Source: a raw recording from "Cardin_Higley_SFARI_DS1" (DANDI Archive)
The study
MeCP2 regulates gene expression; its loss causes Rett syndrome and its excess causes MECP2 duplication syndrome. The authors compare large-scale neocortical activity in awake, head-fixed control, MeCP2 knock-down and MeCP2 overexpression mice.

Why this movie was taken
It is one recording of many, from female mouse 107 of the CRISPR control group; the excerpt was not chosen for its content. No stimulus is listed. Dorsal neocortex, both hemispheres, is seen from above. GCaMP (470 nm excitation) brightens with pooled activity of many cells; the authors corrected for blood flow. Left: fluorescence, fixed contrast, gamma 0.7. Right: dF/F against each pixel's clip mean, smoothed, -4.7% (black) to +5.5% (white), so grey levels are relative to this clip only. Midline and rear-vein changes are likely residual blood signal; mottling is noise. 200 frames cover 0 to 59.7 s, about 0.3 s each (three 10 Hz frames averaged), so fast events blur. Lines were subsampled and enlarged; no motion or bleaching correction was added. The view may be rotated or mirrored; scale not recorded. Wheel speed (2 s means) is 0 until 20 s, then mostly running (up to 33 cm/s), with 0 at 36-38 and 42-44 s. Face movement is 30-39 until 12 s, then mostly 45-60.

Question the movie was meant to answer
How does cortical fluorescence vary over space and time, and does it relate to running or face movement?

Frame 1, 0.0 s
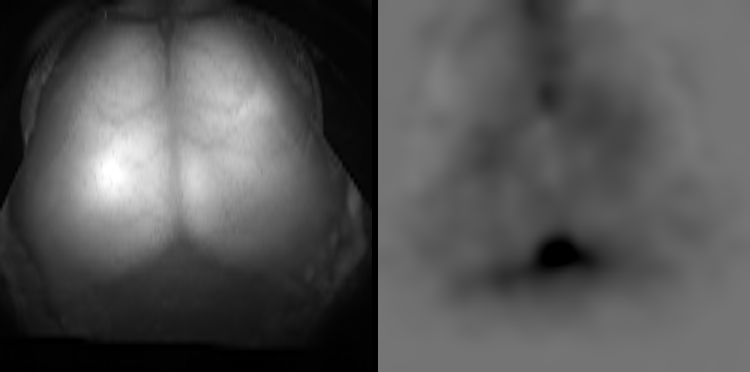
The dorsal neocortex of an awake mouse is seen from above, its two hemispheres divided by the midline sinus and tapering forward from the large veins that separate cortex from the tissue behind. Frontal and motor areas should lie toward the narrow end, somatosensory areas in the middle and visual areas toward the rear. When neurons fire, calcium enters and GCaMP brightens. Each point pools many cell bodies and processes from several layers and, because tissue scatters light, from neighbouring columns too (PMC7647397). In other mouse work, acetylcholine and noradrenaline axons across the dorsal cortex become active with arousal and movement (PMC10238096), which can shift activity widely. This control animal will show how far such shifts accompany running and face movement.

At this moment the mouse is still and its face movement is low. Most of the cortex sits about 1% below its clip average, with patches about 2% below in the central part of both hemispheres, probably including somatosensory cortex. That fits a quiet state, though one frame cannot separate it from a passing dip or slow drift. The strong deficit where the rear veins meet, and the weaker one along the anterior midline, are probably residual blood signal. The brightest raw patch, in one hemisphere, is not raised in dF/F, so it probably reflects baseline expression or illumination rather than extra firing.

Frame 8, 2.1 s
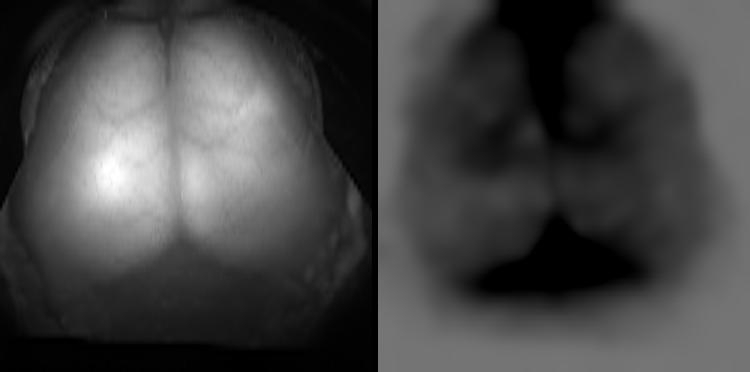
Both hemispheres dip together while the mouse stays still and its face quiet. Cortex first drifts back close to its clip average by about 1.2 s, then falls almost everywhere within the next second. The midline sinus and rear veins fall hardest and spread into broad deficits along the same time course. Because the drop is deepest over the large veins, much of it is probably incompletely corrected blood: more blood volume absorbs more excitation and emitted light. A real pause in firing could contribute, since GCaMP can decay over about this time once calcium entry slows.

The fall is not uniform. Paired patches in central cortex, probably somatosensory or adjoining motor areas, end lower than the cortex behind them, so regional activity may lie beneath the shared dip. The quiet state therefore has no fixed level: this shift occurs without running or strong face movement, and the opening frame caught just one moment of a fluctuating baseline.

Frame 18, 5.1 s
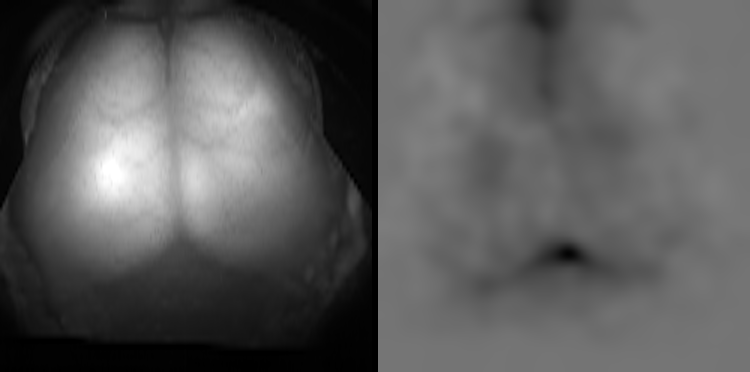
The cortex recovers from the shared dip, but unevenly. Both hemispheres rise partway by 2.7 s, drop again across almost their whole surface by 3.0 s, then climb over about two seconds to near their clip average. The midline sinus and rear veins follow the same sequence and have narrowed by 5.1 s, though their anterior and rear ends are still about 3% low or lower. That shared course strengthens the case that blood drives much of this swing. The renewed drop takes only about 0.3 s, which is quick for ordinary activity-driven vessel dilation or GCaMP decay; a brief change in venous pressure, or an undersampled heartbeat, might contribute, but the frames cannot tell.

The paired central patches behave differently. They blur into the renewed drop, stand out again by 3.6 s, and remain faintly low at 5.1 s after surrounding cortex has recovered. Their bilateral symmetry and lag probably reflect reduced activity in connected somatosensory or motor areas, though local blood signal remains possible. With the wheel still and face movement low, neither behaviour explains the recovery.

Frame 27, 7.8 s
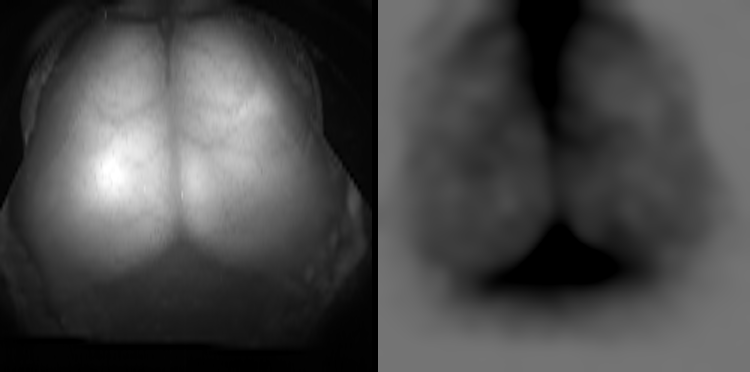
The cortex shows a regional rise between two shared dips. The paired central patches clear by 5.4 s, as most cortex comes close to its clip average, then return within the dip at 6.0 s. From 6.6 to 7.2 s the anterolateral margins of both hemispheres brighten, ending above average while the central patches lag. This bilateral pattern does not follow the large veins, so it probably reflects rising activity in frontal-motor and lateral somatosensory areas, perhaps including face regions. The veins recover partly over the same 0.6 s, so some of the general lift may still be blood. The wheel is still and face movement stays low, so the rise may be spontaneous, although a brief twitch could be missed.

By 7.8 s, within 0.6 s, nearly all cortex falls well below average, and broad deficits surround the midline sinus and rear veins. That vein-centred pattern again suggests mainly residual blood signal, with GCaMP decay after the lateral rise possibly adding to it. The shared dips recur at uneven intervals, so no steady rhythm is evident, and they can hide regional activity.

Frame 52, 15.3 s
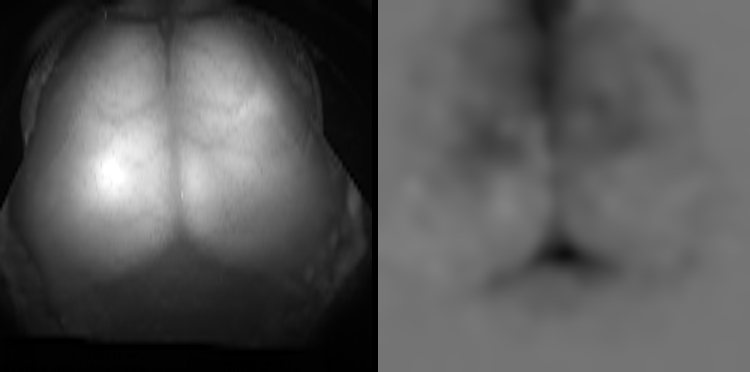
The cortex stays in its fluctuating low state for most of this interval, then climbs back toward its clip average. The dip already under way deepens to about 3% below average at 8.4 s, the lowest level so far. Cortex partly recovers by 9.9 s, falls almost as far at 11.4 s, and dips more mildly at 14.1 to 14.4 s. The midline sinus and rear veins widen and shrink with each swing, so residual blood signal probably still dominates the shared component.

By 15.3 s the venous deficits have shrunk, and a front-to-back difference is clearer. Posterior cortex, probably visual and parietal areas, is at about its average, slightly above it in one hemisphere's medial part, while the paired central patches and frontal cortex stay 1 to 2% below. The patches persist through both deep and shallow dips, supporting relatively low sensorimotor activity, though local vessels could contribute.

Face movement increases after 12 s while the wheel stays still. Rising arousal might aid the late recovery, but the 14.1 s dip comes after that increase, so the link is loose.

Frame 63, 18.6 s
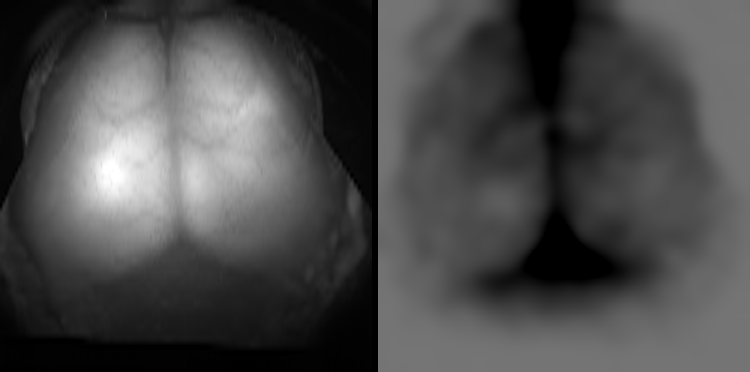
The cortex slips back below its clip average, and its signal partly separates from that of the large veins before both fall together. Posterior cortex loses its slight rise by 15.9 s, and both hemispheres stay a little over 1% low at 16.8 s although the rear veins have nearly cleared. At 17.7 s the opposite holds: the rear veins have darkened again, while the anterolateral margins of both hemispheres rise just above average and the paired central patches stay low. This repeats the lateral rise seen at 7.2 s, so frontal and lateral somatosensory areas, perhaps including face regions, probably become active again. Face movement is now higher, which fits but does not prove that link. By 18.0 s the rise is gone, and venous blood alone does not set the cortical level.

By 18.6 s the midline sinus and rear veins have dropped steeply and cortex has fallen with them, again suggesting mainly blood. Posterior medial cortex in one hemisphere stays relatively higher, as it did at 15.3 s.

The wheel is still but running begins after 20 s, so bracing before movement might raise venous pressure; similar dips without running make that link tentative.

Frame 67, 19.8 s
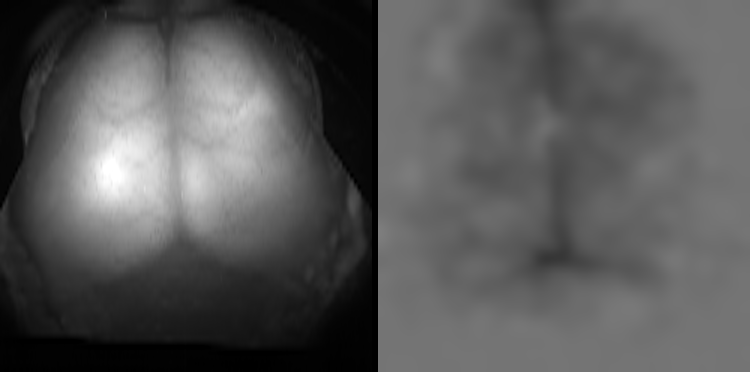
The shared dip reverses just before recorded running begins. The midline sinus and rear veins stay strongly reduced at 18.9 s, then recover steadily over the next 0.9 s, though both are still about 2 to 3% low at 19.8 s, while both hemispheres rise to slightly below their clip average. The largest recovery follows the veins, so falling blood volume or venous pressure probably drives most of it. Renewed firing could add to the cortical rise, but this sequence cannot isolate it.

The rise leaves weak regional differences: frontal cortex stays a little low, more clearly in one hemisphere, while much of the posterior and lateral cortex lies closer to average. The relatively high posterior medial patch seen at 18.6 s blends into its surroundings by 19.2 s, which weakens the case for sustained local activity there.

The wheel is still at zero, so running cannot explain this recovery. Preparation for movement or rising arousal might contribute, but earlier dips also recovered without running.

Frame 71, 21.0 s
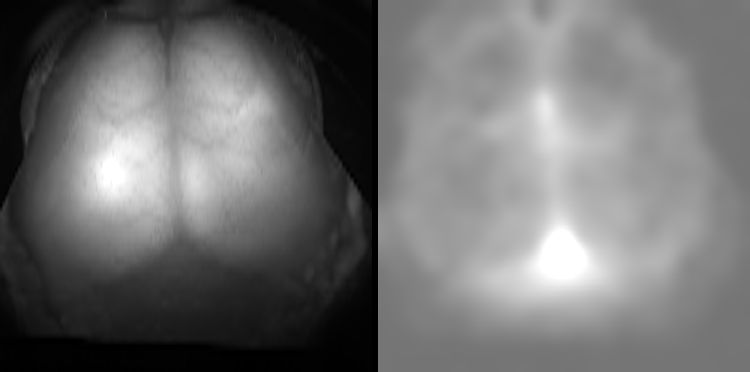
The cortex rises above its clip average as running begins, but the large veins rise far more. Both hemispheres stay near or slightly below average through 20.4 s, when medial cortex on one side of the midline is about 1% low along a sharp edge, a hemispheric difference whose cause is unclear. By 20.7 s the rear vein junction brightens weakly, and within the next 0.3 s it saturates while the midline sinus and all cortex jump upward together. This reverses the earlier dips, so blood probably leaves the sinuses and absorbs less light, perhaps as bracing or breathing changes venous pressure; imperfect correction or movement out of the focal plane could contribute.

Central cortex and bands beside the midline rise most, to about 2%, lateral cortex to about 1.5%, and two paired frontal patches least, to under 1%. In other mice, starting to run raises calcium signal across the cortex (PMC10120783), so some of this rise may be neuronal. However, running onset also brightens calcium-insensitive GFP in cortex, mainly through blood (PMC12119086). The vein-centred pattern prevents a clear split, and the 2 s wheel averages cannot show whether movement came first.

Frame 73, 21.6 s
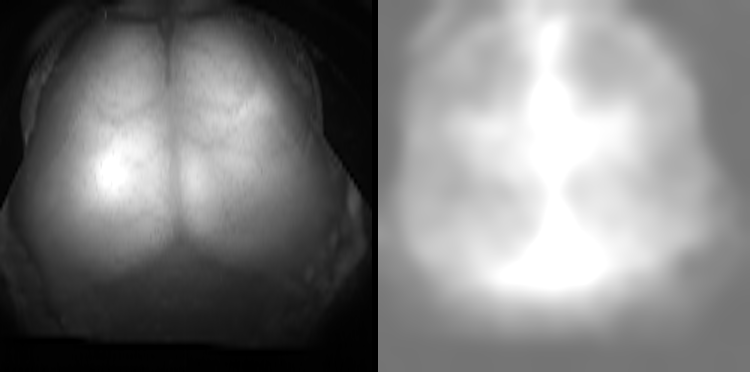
Running onset now brings a regional cortical rise on top of the vein-centred one. Within 0.3 s nearly all of both hemispheres climbs well above the clip average, and paired wings extend sideways from the midline across central cortex, strengthening by 21.6 s. They probably cover medial sensorimotor cortex, including limb and trunk areas, where motor commands and feedback from moving limbs would raise firing. Their bilateral shape and extension away from the large veins make calcium entry more likely than at 21.0 s, and the rise is fast enough for GCaMP.

The two frontal patches also rise above average but still lag, as does cortex just lateral and behind the wings, so recruitment is uneven. Posterior cortex brightens too, perhaps through arousal.

The midline sinus and rear veins saturate and broaden, so blood leaving them, or brain movement, probably still adds to the medial signal. Saturation hides how large that part is.

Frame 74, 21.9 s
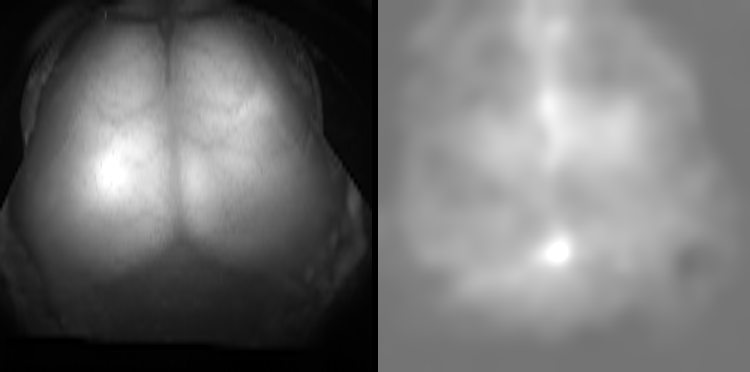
The shared part of the running-onset rise recedes within 0.3 s, yet every cortical area stays above its clip average. Most cortex falls from about 3.2% to 1.9%. The midline sinus narrows but remains clearly bright, and the rear veins shrink to one bright spot at their junction, which loses nearly half its height. A loss this fast, largest over the vessels, probably reflects blood partly refilling the sinuses or the brain settling after a movement. GCaMP decay could add to it but should not follow the veins.

The paired central wings dim too, by about 1.5%, but at 3 to 4% remain the highest broad cortical areas, now as separate patches on either side of the midline, stronger in one hemisphere. Their persistence after the venous signal shrinks strengthens the case for sensorimotor firing during running. They lost about as much as the rest of cortex, however, so part of their earlier height was evidently shared with the blood signal. The frontal patches and the cortex behind the wings still lag, so recruitment stays uneven.

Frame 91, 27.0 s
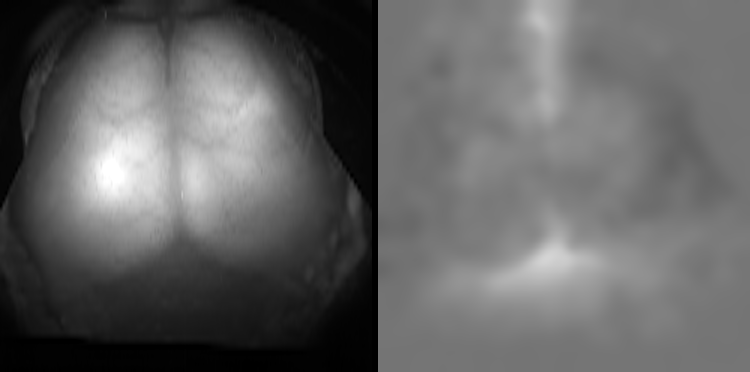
The paired central patches stay active for nearly five seconds after onset, then fade although wheel speed stays high. They wax and wane: distinct at 22.8 s, strongest at 23.1 s at 4 to 5%, lower at 23.7 to 24.0 s, and raised again at 25.2 s, especially in one hemisphere. The rear vein junction is bright at both peaks, so blood may add to them. It is just as bright at 23.7 s, when the patches stand out less, and it is at its dimmest at 22.8 s, when they are distinct. This partial mismatch supports sensorimotor firing, probably in limb areas. Frontal patches stay lower.

From 26.1 s the central patches and surrounding cortex dim, and by 27.0 s most cortex is near its clip average, with lateral cortex in one hemisphere slightly below. The rear veins also shrink, so blood probably contributes to the decline. Wheel speed averages 28 cm/s at this point, so running does not hold cortex at its onset level. An arousal burst that wanes, or adaptation as movement becomes steady, could explain this; in other mice, widespread onset activity also declines as steady walking is reached (PMC10120783).

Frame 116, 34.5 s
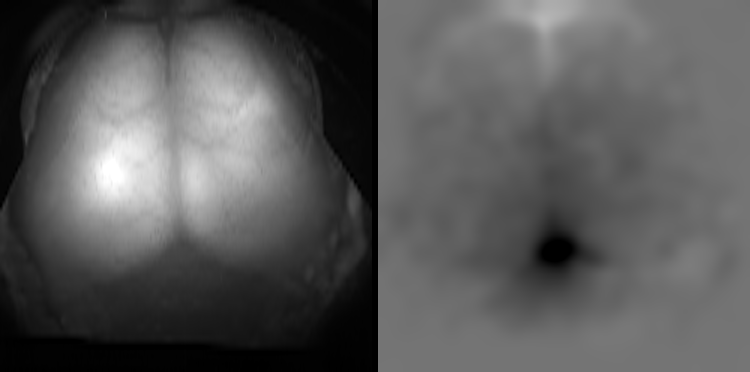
The cortex rises and falls during running, then drops below its clip average as the mouse slows. Most of both hemispheres rise with the rear veins at 28.2 to 28.8 s, settle by 29.4 s, and rise again at 30.6 and 32.1 s, so blood probably drives much of this. Central patches still emerge, more clearly in one hemisphere at 28.2 s and in the other at 32.1 s, suggesting that limb sensorimotor areas are recruited intermittently and unequally.

Between 32.7 and 33.3 s nearly all cortex falls from about 1% above average to just below it. The rear veins and anterior midline fall steeply over the same 0.6 s but end above average, so blood could drive the drop, with waning firing adding to it. By 34.5 s the rear vein junction has fallen far below average but the anterior midline stays raised, while cortex is only slightly low. These vessels therefore do not always act as one blood signal. Wheel speed averages 13 cm/s from 32 s and 6 cm/s from 34 s, after 24 to 28 cm/s, and face movement eases too, so the fall accompanies slowing and probably lower arousal rather than steady running.

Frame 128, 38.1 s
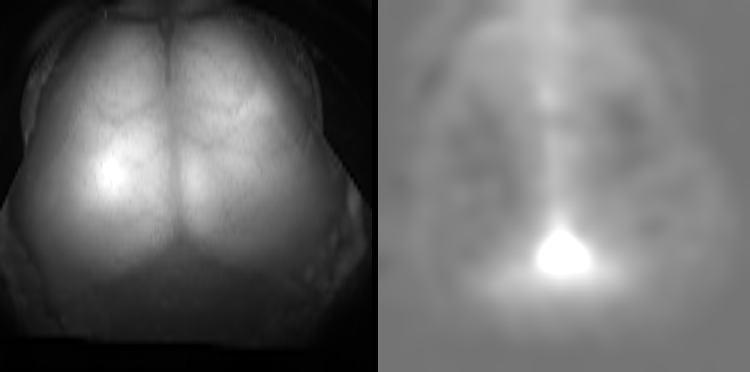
The cortex settles into a low sensorimotor state around the pause in running, with paired central patches low on both sides as they were during opening rest. By 35.1 s frontal cortex sits slightly above its clip average while central and posterior cortex is about 2% below it. The patches stay lower than surrounding cortex through the vein-linked rise at 35.7 s and fall at 36.3 s. At 37.2 s they remain nearly 2% low although the rear veins are nearly neutral, so sinus blood alone cannot explain them. Reduced limb movement and feedback probably lower firing there. The deficit appears before the zero-speed period, when the mouse has already slowed to 6 cm/s, though local vessel dilation may contribute.

At 38.1 s, near the resumption of running, the rear junction saturates and all cortex jumps upward. The patches gain at least as much as frontal cortex in this step, but from a lower start, so they still look dark against it. The venous part resembles the first onset at 21.0 s, so movement-linked blood or brain shifts probably recur; arousal may lift frontal firing too. The cortical order differs, since central cortex already led frontal cortex at 21.0 s. No central wings have appeared yet.

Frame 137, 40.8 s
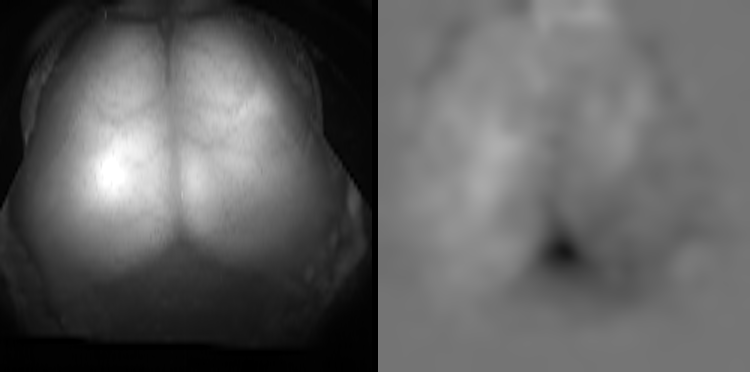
Resumed running brings sensorimotor cortex back above its clip average, and the rise becomes clear once the venous signal falls away. The low central patches fill in by 38.4 s, within 0.3 s, while the rear veins stay saturated and frontal cortex has stopped rising. The veins then fall by more than half by 39.0 s, saturate again at 39.6 to 39.9 s as most cortex brightens, and shrink by 40.2 s. These broad swings probably carry much blood or brain-movement signal, as at 21.0 s.

By 40.8 s the rear junction is well below average, yet elongated central patches in both hemispheres remain raised, at about 2% in one, where the patch reaches further back, and about 1% in the other. Sinus blood alone cannot explain opposite changes, so limb motor commands and sensory feedback probably sustain firing there. The stronger patch overlaps the brightest raw area, but any sideways brain movement here is too small to make a rise of this size. The response is weaker than at the first onset, without the broad wings; slower running, at 9 to 14 cm/s, or arousal that is already raised could explain that.

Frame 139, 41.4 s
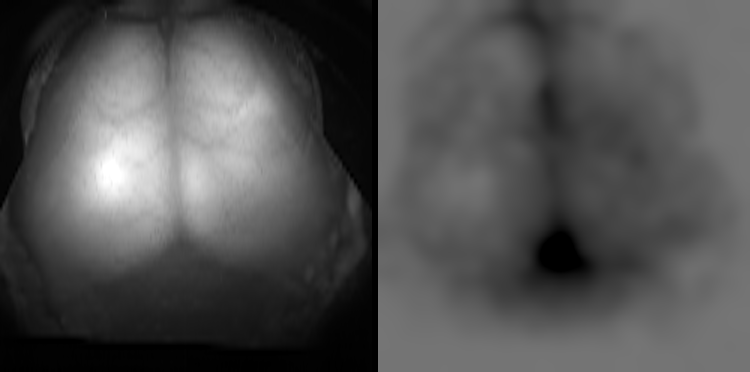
The resumed-running rise gives way within 0.6 s to another shared dip, just before the wheel record reaches zero at 42 s. The rear vein junction, already low, deepens to the bottom of the scale, and the midline sinus darkens along much of its length by 41.1 s as cortex in both hemispheres falls. Refilling sinuses therefore probably cause much of this drop, perhaps as posture or breathing changes with slowing, though the 2 s averages cannot time the stop. The veins were low before cortex fell, so the opposite changes at 40.8 s may partly reflect a lag between them, which weakens that evidence for sustained firing.

The hemispheres fall unequally. In one, a raised area shifts behind the central patch, probably into parietal cortex, and stays slightly above its clip average at 41.1 s and near it at 41.4 s. The central patch in front of it falls to about 1% below by then, and central cortex opposite drops to about 2% below. Residual activity or slow GCaMP decay could explain the difference; a one-sided difference in local blood remains possible, while sideways movement is too small to produce it.

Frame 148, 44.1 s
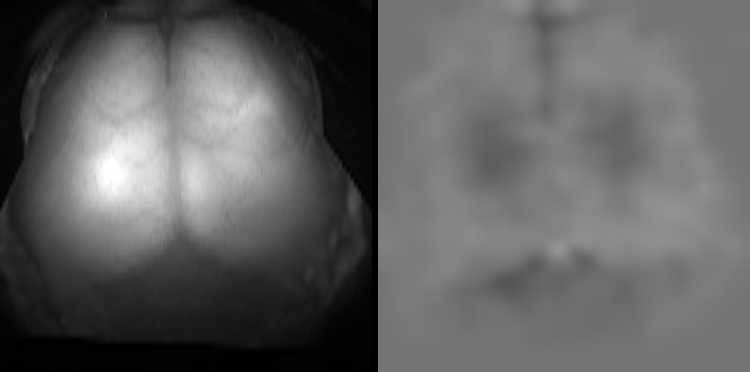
With the wheel at zero, sensorimotor cortex returns to its low state while the rest of the cortex recovers around it. The rear veins partly clear at 42.0 s, darken again within 0.3 s as most cortex dips with them, stay dark through 43.2 s, and are almost neutral by 44.1 s, so blood probably still drives that shared swing.

The paired central patches follow a different course. They are barely distinct at 42.0 s, stand out by 42.6 to 43.2 s, and remain below average at 44.1 s although frontal, lateral and posterior cortex has risen slightly above it. Their gap from surrounding cortex, about 1.6% at 43.2 to 43.5 s, is the widest so far. Sinus blood cannot explain that contrast, though local vessel dilation after running could contribute. The same bilateral pattern appeared during opening rest and around the earlier pause, which strengthens the link with reduced limb commands and feedback. Face movement is also low in this pause, at 32 after 48, so it does not explain the surrounding rise; preparation to run again or constricting vessels might, but the frames cannot separate these.

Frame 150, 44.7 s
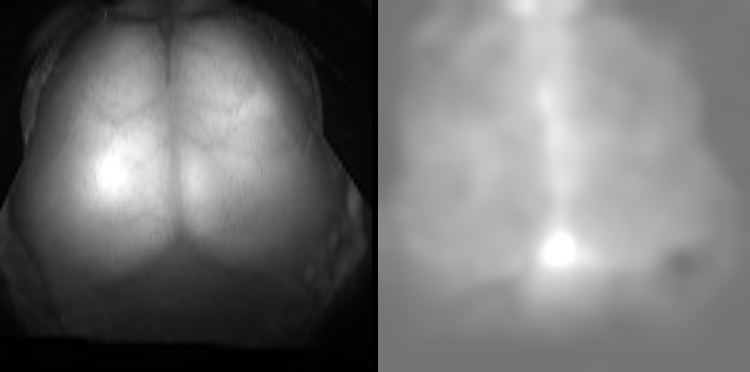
Sensorimotor cortex leaves its low state again as the wheel record returns to running, this time over two steps. The rear vein junction goes from nearly neutral to saturated by 44.4 s, and all cortex rises by about 1% in the same 0.3 s. The central patches rise as much as their surroundings but keep their deficit, so they still stand out as darker. By 44.7 s the patches have gained another 2 to 3% and filled in, the midline sinus has brightened along its length, and all cortex is above its clip average.

The shared part probably comes from blood leaving the sinuses or slight brain movement as the body braces. The patches, however, gain more than neighbouring cortex in the last 0.3 s, while the rear junction no longer rises, which the sinuses alone do not explain; returning limb commands and feedback probably raise firing there. At 38.1 s the patches made their larger step together with the veins, so a fixed vein-first order is not established, and the 2 s wheel averages cannot time the first step. No distinct central wings have formed yet.

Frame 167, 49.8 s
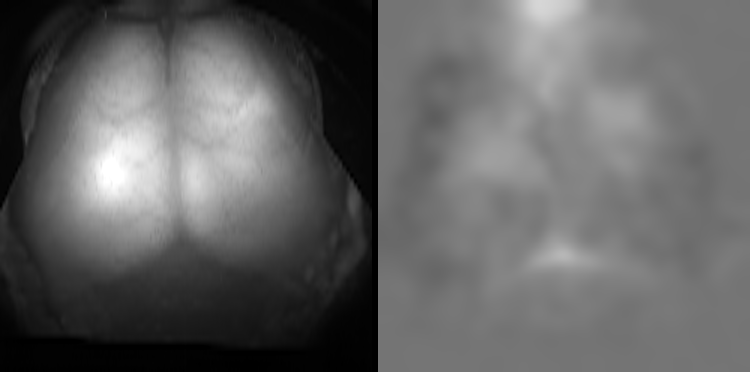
Sensorimotor cortex is recruited in two separate bursts after running resumes, so strong activation is not confined to the first onset. By 45.3 to 45.6 s central patches in both hemispheres reach nearly 5% as the midline sinus and rear veins saturate. By 46.5 s the patches have blended into a lower cortical level while the rear veins stay saturated, and most cortex is within about 1% of its clip average by 48.0 s.

At 48.3 s the central patches rise again, before the rear veins have brightened much. By 48.6 to 48.9 s broad paired areas resembling the onset wings exceed 5%, as high as in the first burst although the rear veins are lower, while posterior medial cortex, probably retrosplenial or medial visual, lags beside them. Vein-led blood therefore fits this burst less well, and limb motor commands and feedback probably drive it. By 49.8 s most of it has collapsed, yet the central patches remain slightly raised and the lateral margins fall below average. The focal peak at 45.6 s overlaps the brightest raw area, but sideways movement is too small to make it. No wheel stop separates the bursts; changing speed or arousal could trigger the second.

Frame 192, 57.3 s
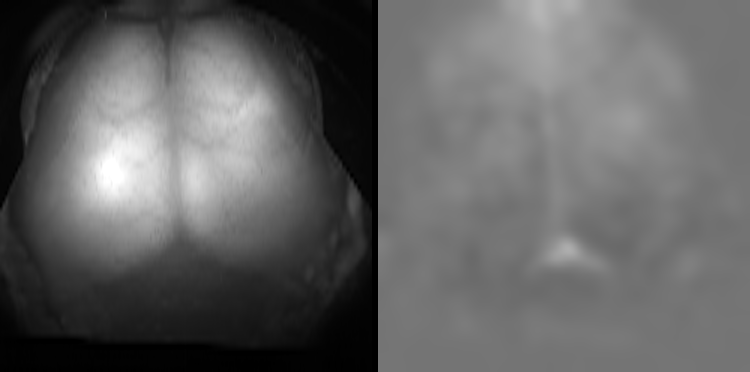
The cortex brightens broadly once more, shows a separate posterior rise, then declines to a low state as the mouse slows and partly recovers. At 51.0 s both hemispheres rise with the saturated midline and rear veins, so blood probably contributes much of it, with arousal possibly adding firing. At 52.2 s a central patch stands out in one hemisphere, and patches on both sides persist at 52.5 s while the rear junction falls below average. That mismatch favours limb sensorimotor activity.

At 53.7 s the rear junction saturates briefly. By 54.0 s it has dropped below average and frontal cortex has dimmed, yet posterior cortex in both hemispheres, probably visual and parietal areas, stands nearly 2% high and remains so at 54.3 s. Vein signal cannot explain this pattern, so firing there probably rose, perhaps with arousal or self-motion signals; face movement is high but no stimulus is listed. The rise fades by 54.9 s.

By 55.8 to 56.1 s central and posterior cortex is up to 1% low while frontal cortex stays near average. Wheel speed falls from 19 to 6 cm/s from 56 s, so this low accompanies slowing, though it begins slightly earlier. By 57.3 s cortex has recovered, slightly more frontally.

